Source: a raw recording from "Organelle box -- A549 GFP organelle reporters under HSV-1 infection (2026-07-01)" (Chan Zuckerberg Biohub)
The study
Live A549 human lung adenocarcinoma cells, each well carrying one GFP-tagged organelle marker, are filmed uninfected or with mCherry-tagged herpes simplex virus 1 (HSV-1) at MOI 3, on a spinning-disk confocal.

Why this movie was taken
It is one of 16 fields of the infected well for the SLC3A2 marker; 9 fields of well A3 are the uninfected control. The collection records organelle markers with and without infection; this field was not chosen for what it shows. Four panels show one field: top left, GFP-SLC3A2 (plasma membrane), a maximum projection that may not span the cells' whole depth; top right, label-free phase, one plane; bottom left, the virus's mCherry, which fills infected cells, one plane; bottom right, Hoechst (DNA), one plane. There are 7 frames, at 0, 3, 6, 9, 12, 15 and 18 h after virus was added; 0.351 µm per pixel. Cells can move, divide or detach unseen between frames. Fluorescence is shown at gamma 0.7 with fixed contrast, and the brightest parts can saturate. Bleaching, drift and focus are not corrected. Fields of one well may overlap and are not independent replicates.

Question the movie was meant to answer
What happens, if anything, to the plasma membrane marker, cell shape, nuclei and viral mCherry signal over 18 h after virus is added?

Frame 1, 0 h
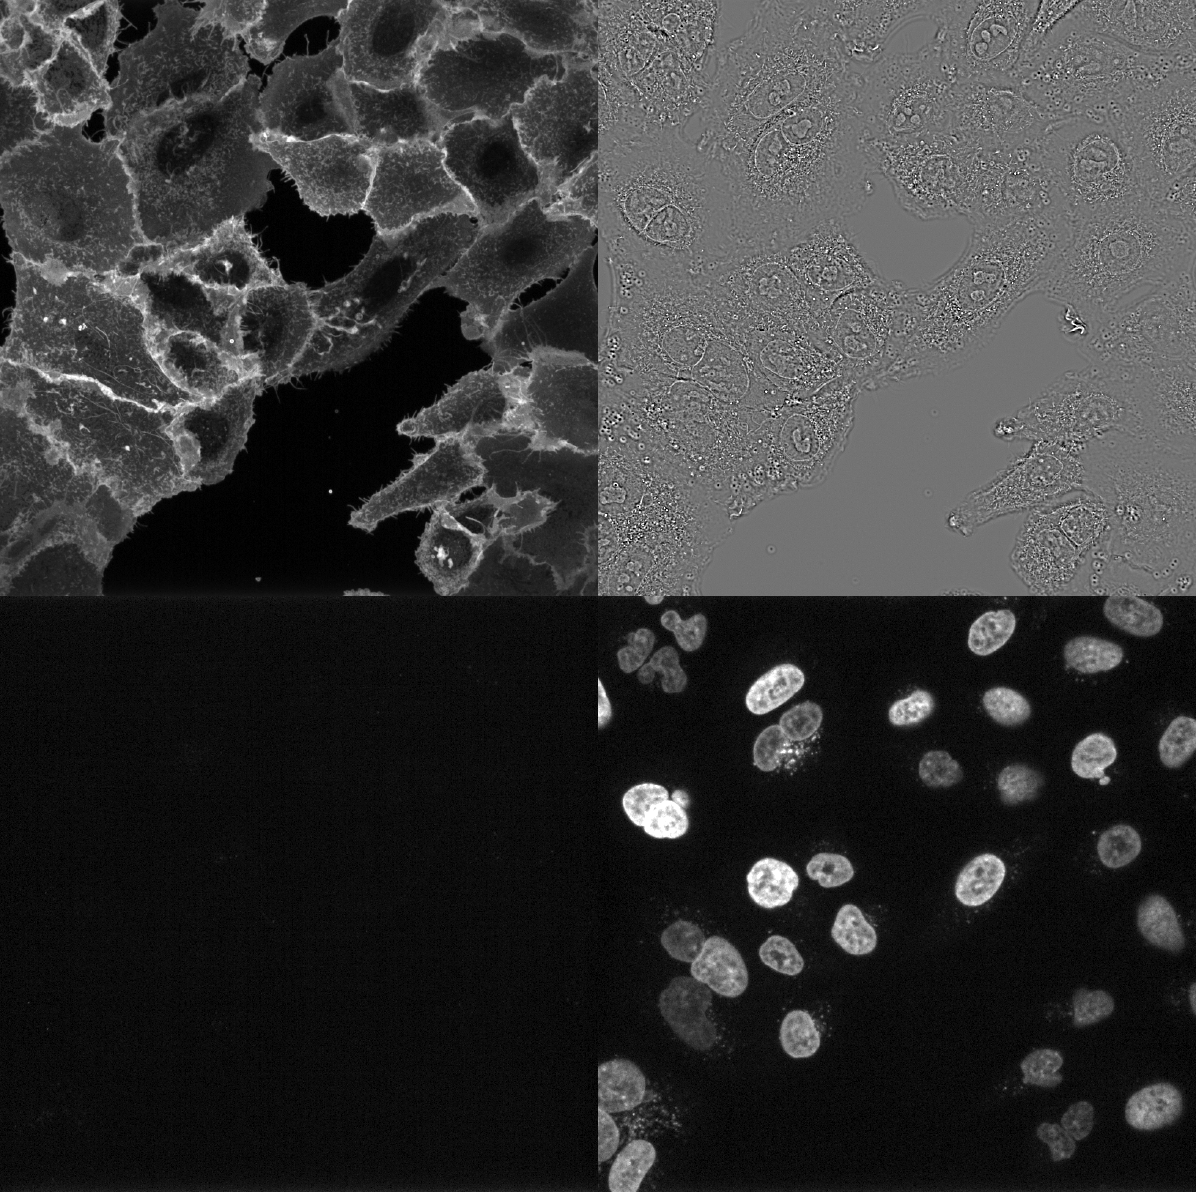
These A549 lung carcinoma cells form a spread epithelial sheet with open gaps, and they are still in their pre-expression state. Their tagged protein, SLC3A2 (CD98 heavy chain), is known to carry amino acid transporters such as LAT1 to the cell surface and to support β1-integrin signalling. It outlines each cell, strongest where neighbours abut and two steep membranes add up in the projection. It also marks fine protrusions along free edges and small surface specks, probably microvilli or ruffles. A few cells hold bright internal clusters beside the nucleus, probably endosomal or Golgi-associated protein in transit.

Most nuclei are smooth ovals with textured chromatin and Hoechst-poor holes that match the nucleoli seen in phase. Several are lobed or clustered, a baseline irregularity that should not later be blamed on infection.

HSV-1 normally fuses with cells, sends its capsids to nuclear pores, then expresses genes and replicates DNA in the nucleus. The mCherry channel is essentially at background, as expected before viral expression, so it cannot yet show which cells have taken up virus. At MOI 3, random delivery would leave only about 5% uninfected. The experiment asks whether infection then alters SLC3A2 distribution, adhesion and nuclear structure; other work reports CD98 heavy chain moving to the nuclear membrane in HSV-1-infected cells.

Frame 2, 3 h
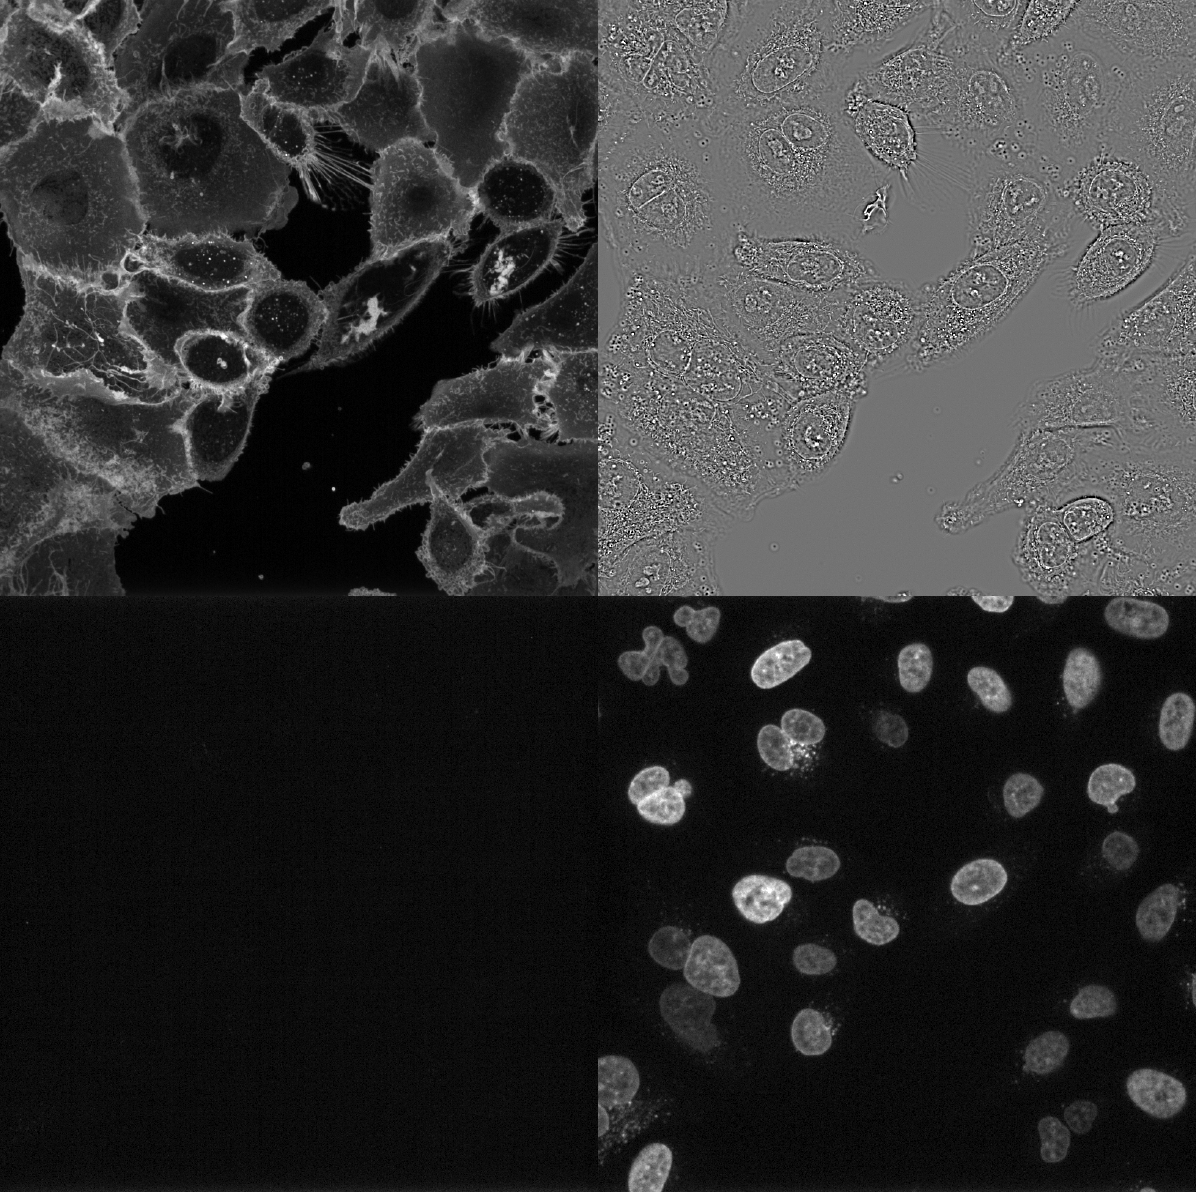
Several cells have pulled in their edges, while the virus still gives no detectable mCherry, so entry or early gene expression may be under way below detection. The cell above the gap has shifted away from it, leaving long SLC3A2-positive retraction fibres, membrane tethers still attached to its former footprint. Near the right edge, two neighbours have become compact and the gap has opened around one of them, so some adhesion has been lost. Other cells stay broadly spread. Cell cover falls from about 77% to 72% of the field, whereas three uninfected fields gain 3–7 points in the same interval. The loss is small and infected fields vary, so early infection could be weakening adhesion, but ordinary A549 migration could also contribute.

Those compacting cells and several neighbours show more SLC3A2 inside: puncta, or large clusters near the nucleus. This fits endocytosed or retained protein in endosomes or Golgi, though rounding also stacks membrane in the projection. No clear nuclear-envelope ring has formed.

Nuclei remain intact. Some, such as the elongated gap-edge cell's, have smoother chromatin with less distinct holes, possibly early reorganisation or a focus difference. Nuclear Hoechst drops by about a quarter, more than in uninfected fields, so dye loss or bleaching alone is unlikely to explain it; altered chromatin or focus may add to it.

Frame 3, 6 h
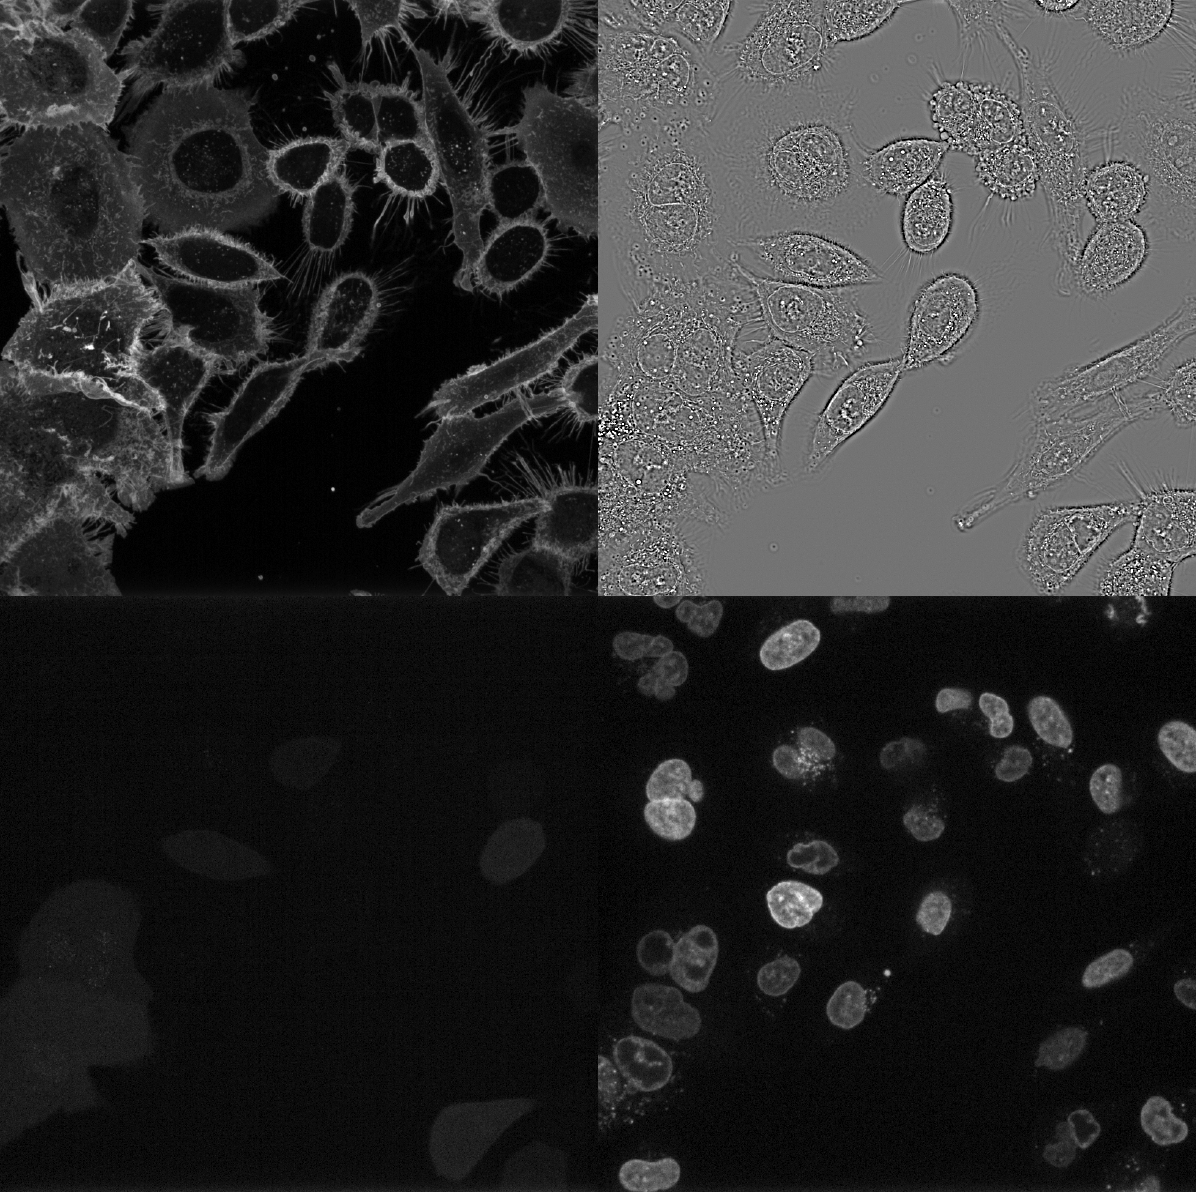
Viral gene expression has become detectable: faint mCherry now fills several cells, including the large spread cells at lower left, the spindle cell bordering the gap and, most clearly, the lower of the compact pair at right. Many of their nuclei, smooth or textured at 3 h, now have large Hoechst-poor cavities with DNA pushed to the rim or into folds. This fits viral replication compartments displacing host chromatin, although nothing here labels viral DNA and nucleoli also exclude dye. Cells without visible mCherry may simply lag behind.

Two of the lower-left cells have probably fused. A granule-free strip separated them at 3 h; now granular cytoplasm and mCherry run continuously between their nuclei without a step, as when viral glycoproteins merge neighbours, though tight overlap is not excluded.

Retraction has spread: cover falls to about 51% while uninfected fields keep filling. Once-flat cells above the gap are small and rounded, joined by narrow contacts and fringed with SLC3A2-positive retraction fibres. The match with mCherry is imperfect, since the lower-left positive cells stay spread while several retracted ones show none.

SLC3A2 still outlines the surface, without a clear nuclear ring. The large perinuclear clusters seen at 3 h are no longer evident, which argues against steady intracellular accumulation.

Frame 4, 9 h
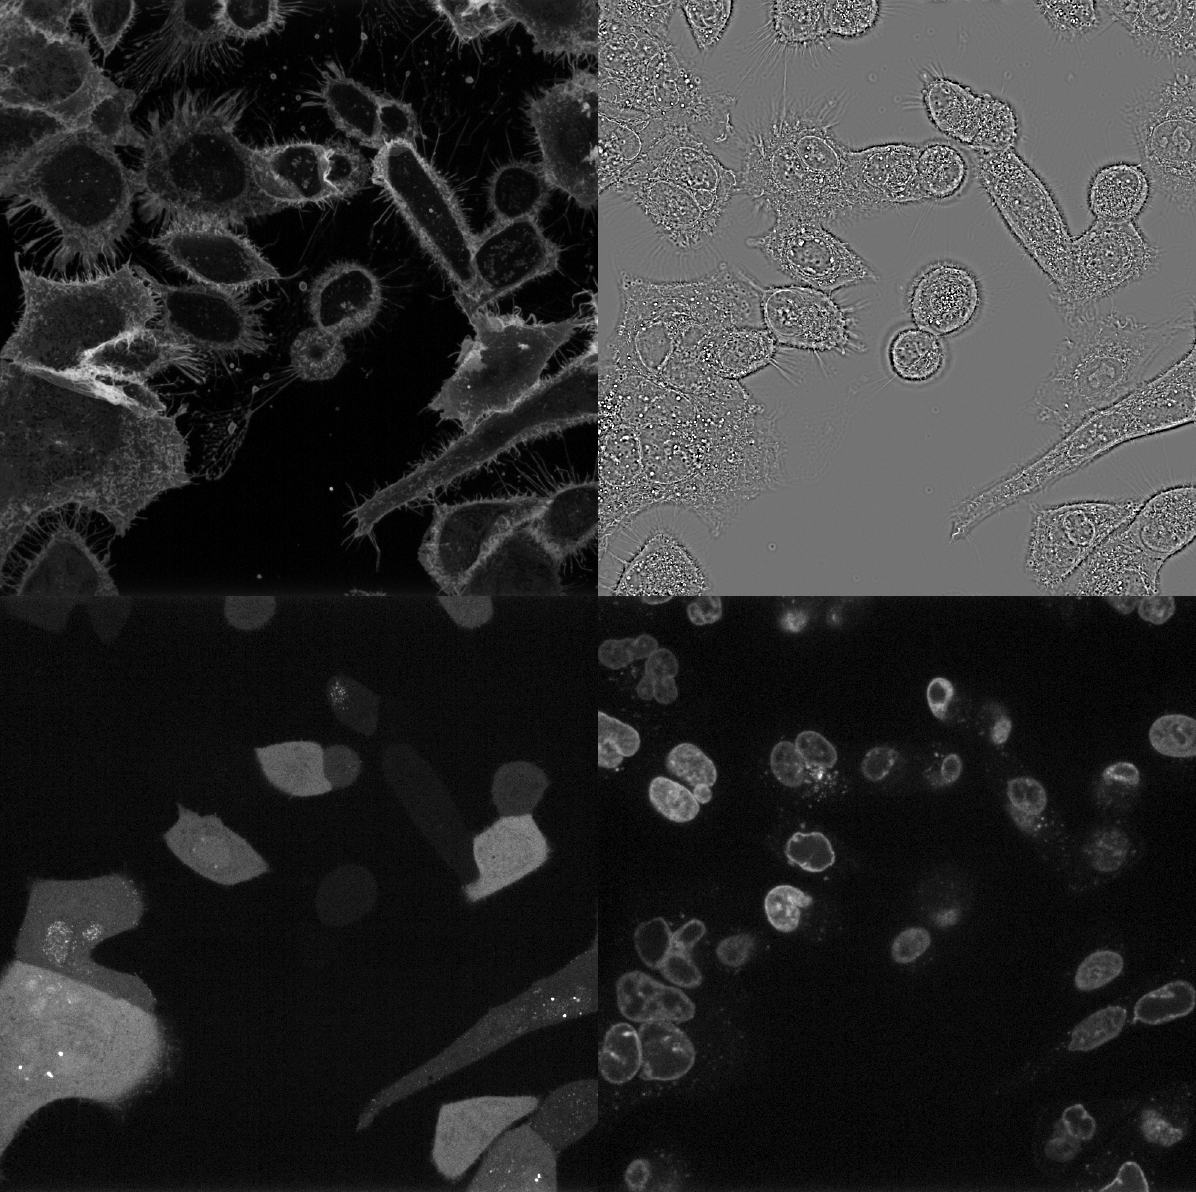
Viral gene expression has moved from barely detectable to strong in part of the sheet, and its timing differs between cells; about half the nuclei now lie in mCherry-positive cells. The lower-left giant cell, the lower cell of the compact pair at right and a comma-shaped cell at lower right have brightened most; the spindle cell bordering the gap is clearly positive but dimmer. Touching neighbours remain dim or negative, which fits differences in viral dose, entry time or host state. The giant cell now gathers three nuclei in one uniform mCherry signal without an internal SLC3A2 border, which strengthens the case for fusion.

Host chromatin is reorganising further in expressing cells. The spindle cell's nucleus is now a thin, buckled Hoechst rim around an emptied interior, as expected if replication compartments expand. The mCherry-negative binucleate cell at left keeps textured chromatin. Two cells also show mCherry granules over Hoechst-poor nuclei, possibly viral assembly sites if the tagged protein is structural.

Adhesion does not simply follow mCherry. The joined pair beside the gap has rounded up, leaving an SLC3A2-positive footprint, yet shows little or no mCherry, whereas the bright cell at right has become angular and partly respread. SLC3A2 remains mainly at the surface. Small patches now dot that cell and the tapered central expresser, with no convincing nuclear-envelope ring.

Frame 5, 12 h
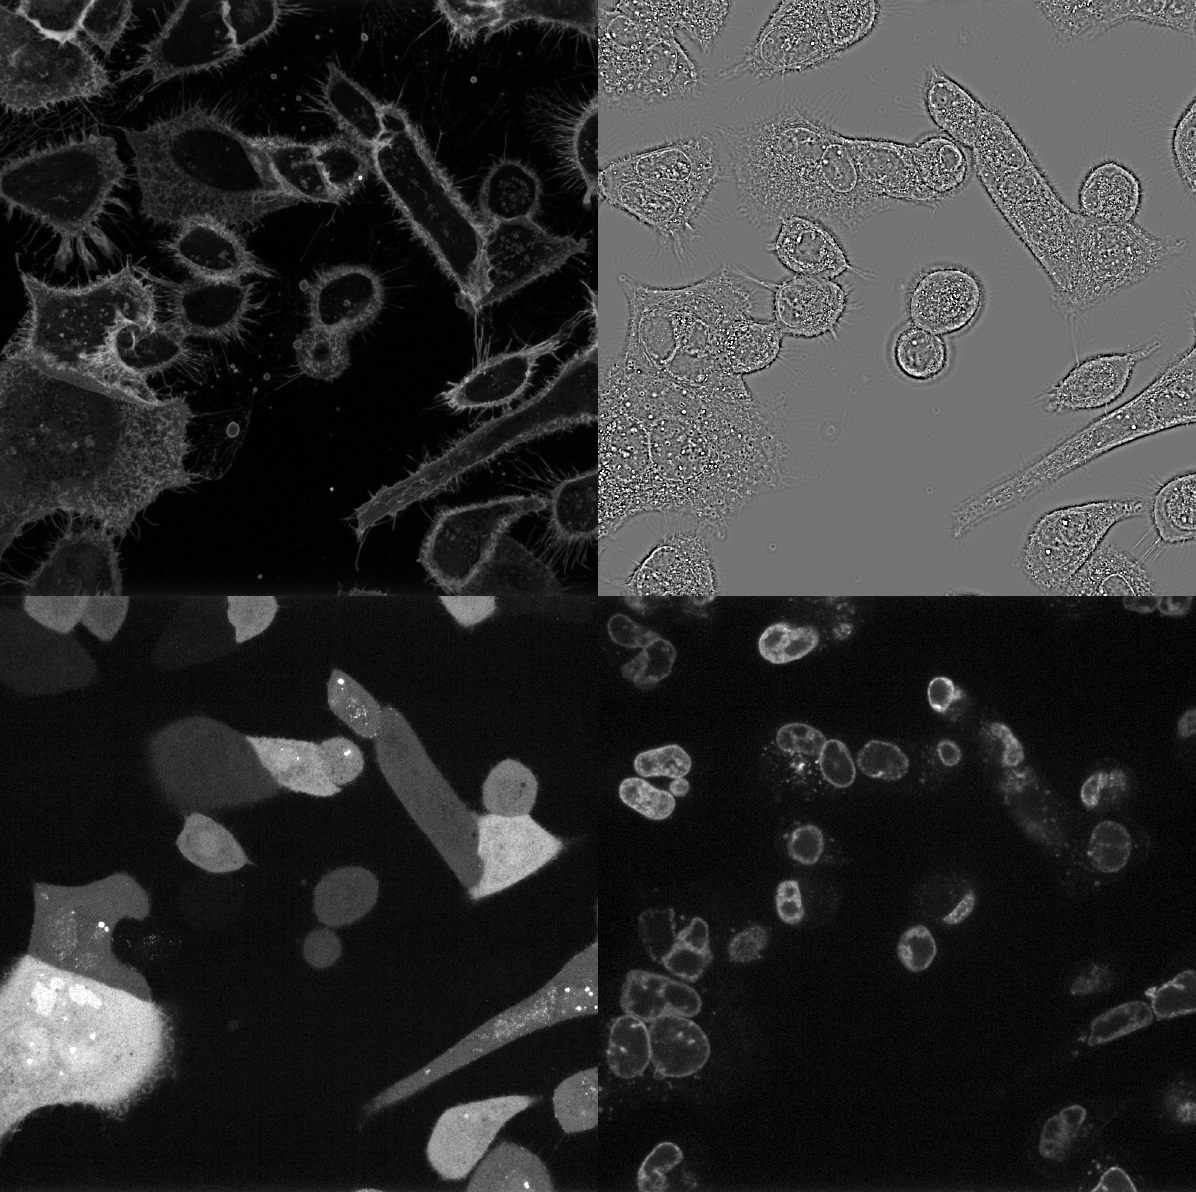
Viral gene expression is now recruiting late cells while early ones intensify, and about five in six nuclei lie in cells with at least faint mCherry. The rounded gap-side pair, dim or dark at 9 h, is now clearly mCherry-positive, as are the elongated cell and, weakly, the large spread cell touching the central expressers. Rounding therefore preceded clear mCherry in that pair, consistent with infection below detection, though it does not prove cause. A small cell wedged at the elongated cell's tip, dark at 9 h, now matches its mCherry level, so the two may be fusing, although an SLC3A2 border remains.

In the lower-left giant cell, mCherry forms broad, irregular patches inside a nucleus, roughly filling its Hoechst-poor cavities. This strengthens the case for replication compartments: mCherry-tagged viral protein probably concentrates where host chromatin has been displaced. The binucleate left cell remains negative and keeps textured chromatin.

Adhesion remains uneven. The spindle cell bordering the gap contracts, and an mCherry-negative cell beside the long, thin expresser at lower right has retracted from a broad sheet into a compact spindle, while the giant cell stays spread. SLC3A2 persists at the surface. Ring-like patches a few micrometres across now appear over several expressing cells, some outside the nucleus: probably internal vesicles or surface domains, not a nuclear ring.

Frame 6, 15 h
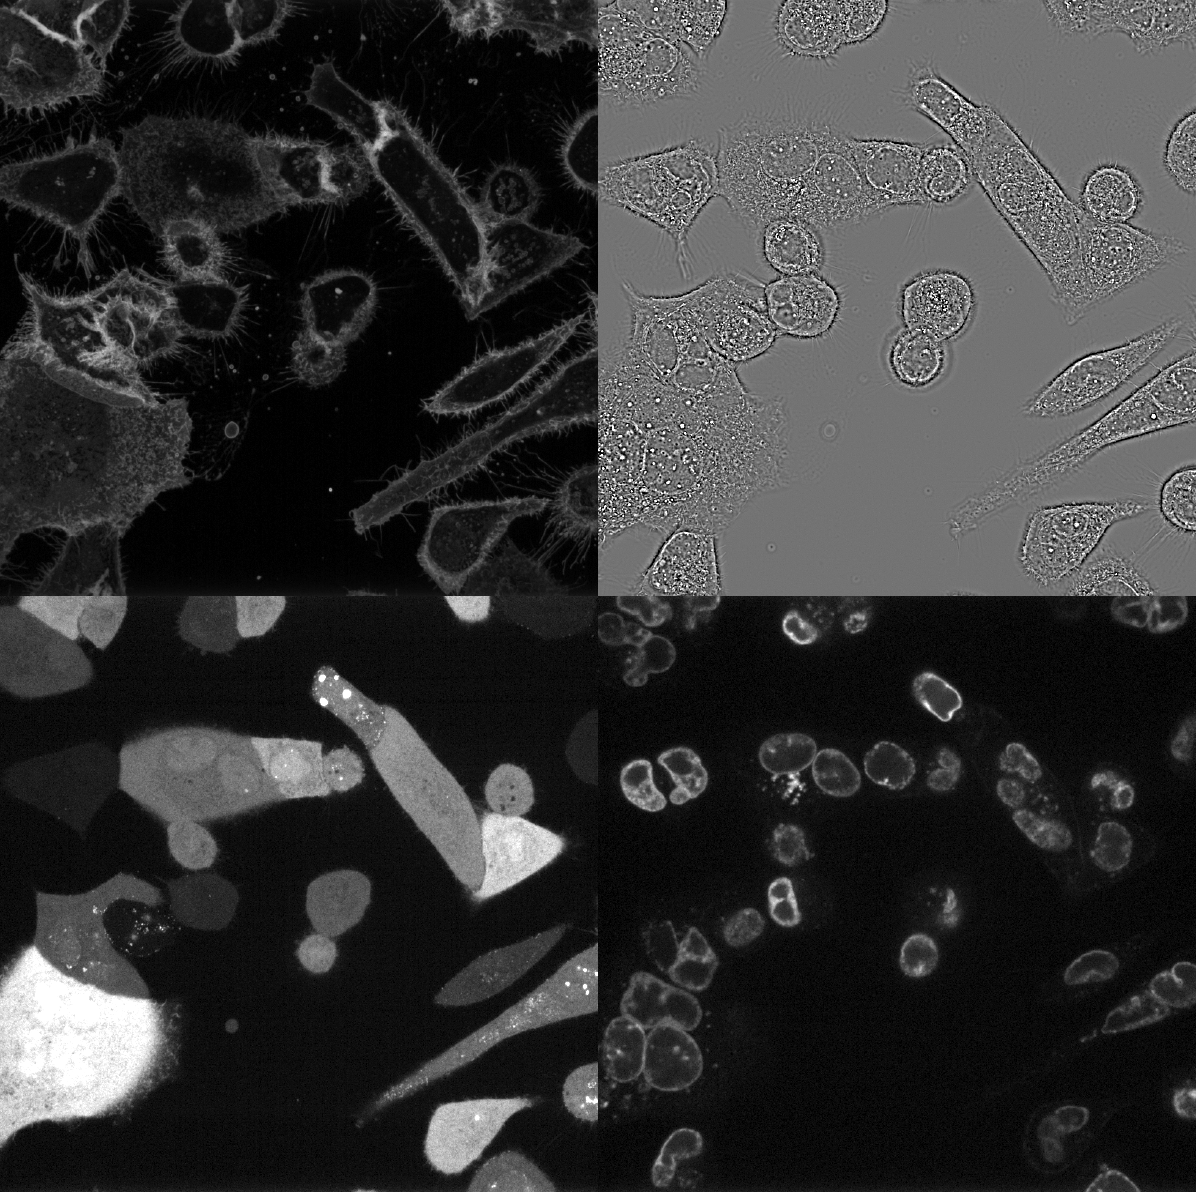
Viral expression has now reached nearly every cell that lagged. The binucleate left cell has crossed from dark to faint mCherry, a rounded cell beside the lower-left group has risen from barely visible to faint, and the compact cell beside the long, thin expresser is clearly positive. As the left cell turns on, its textured chromatin opens into larger Hoechst-poor cavities with bright rims, which again ties nuclear reorganisation to infection. The large spread cell brightens and its nuclei now exceed its cytoplasm, so tagged protein is probably accumulating there. The giant cell is close to saturation, so its nuclear patches can hardly be followed. The elongated cell now shows three nuclei, and the small cell at its tip is no longer distinct, as expected if they fused.

The cell capping the elongated one has gone from one large mCherry body to about four, lying over its chromatin-emptied nucleus, with finer puncta outside. These are probably viral assembly sites or protein aggregates. One nearly dark cell beside the lower-left group carries bright puncta over only a faint diffuse signal; it may be a slow expresser assembling virus or may have taken up material from neighbours.

Adhesion still varies: the former spindle cell bordering the gap and a cell at the top edge have rounded, while the newly positive compact cell has lengthened again. SLC3A2 remains at the surface and in the ring-like patches, with no clear nuclear ring.

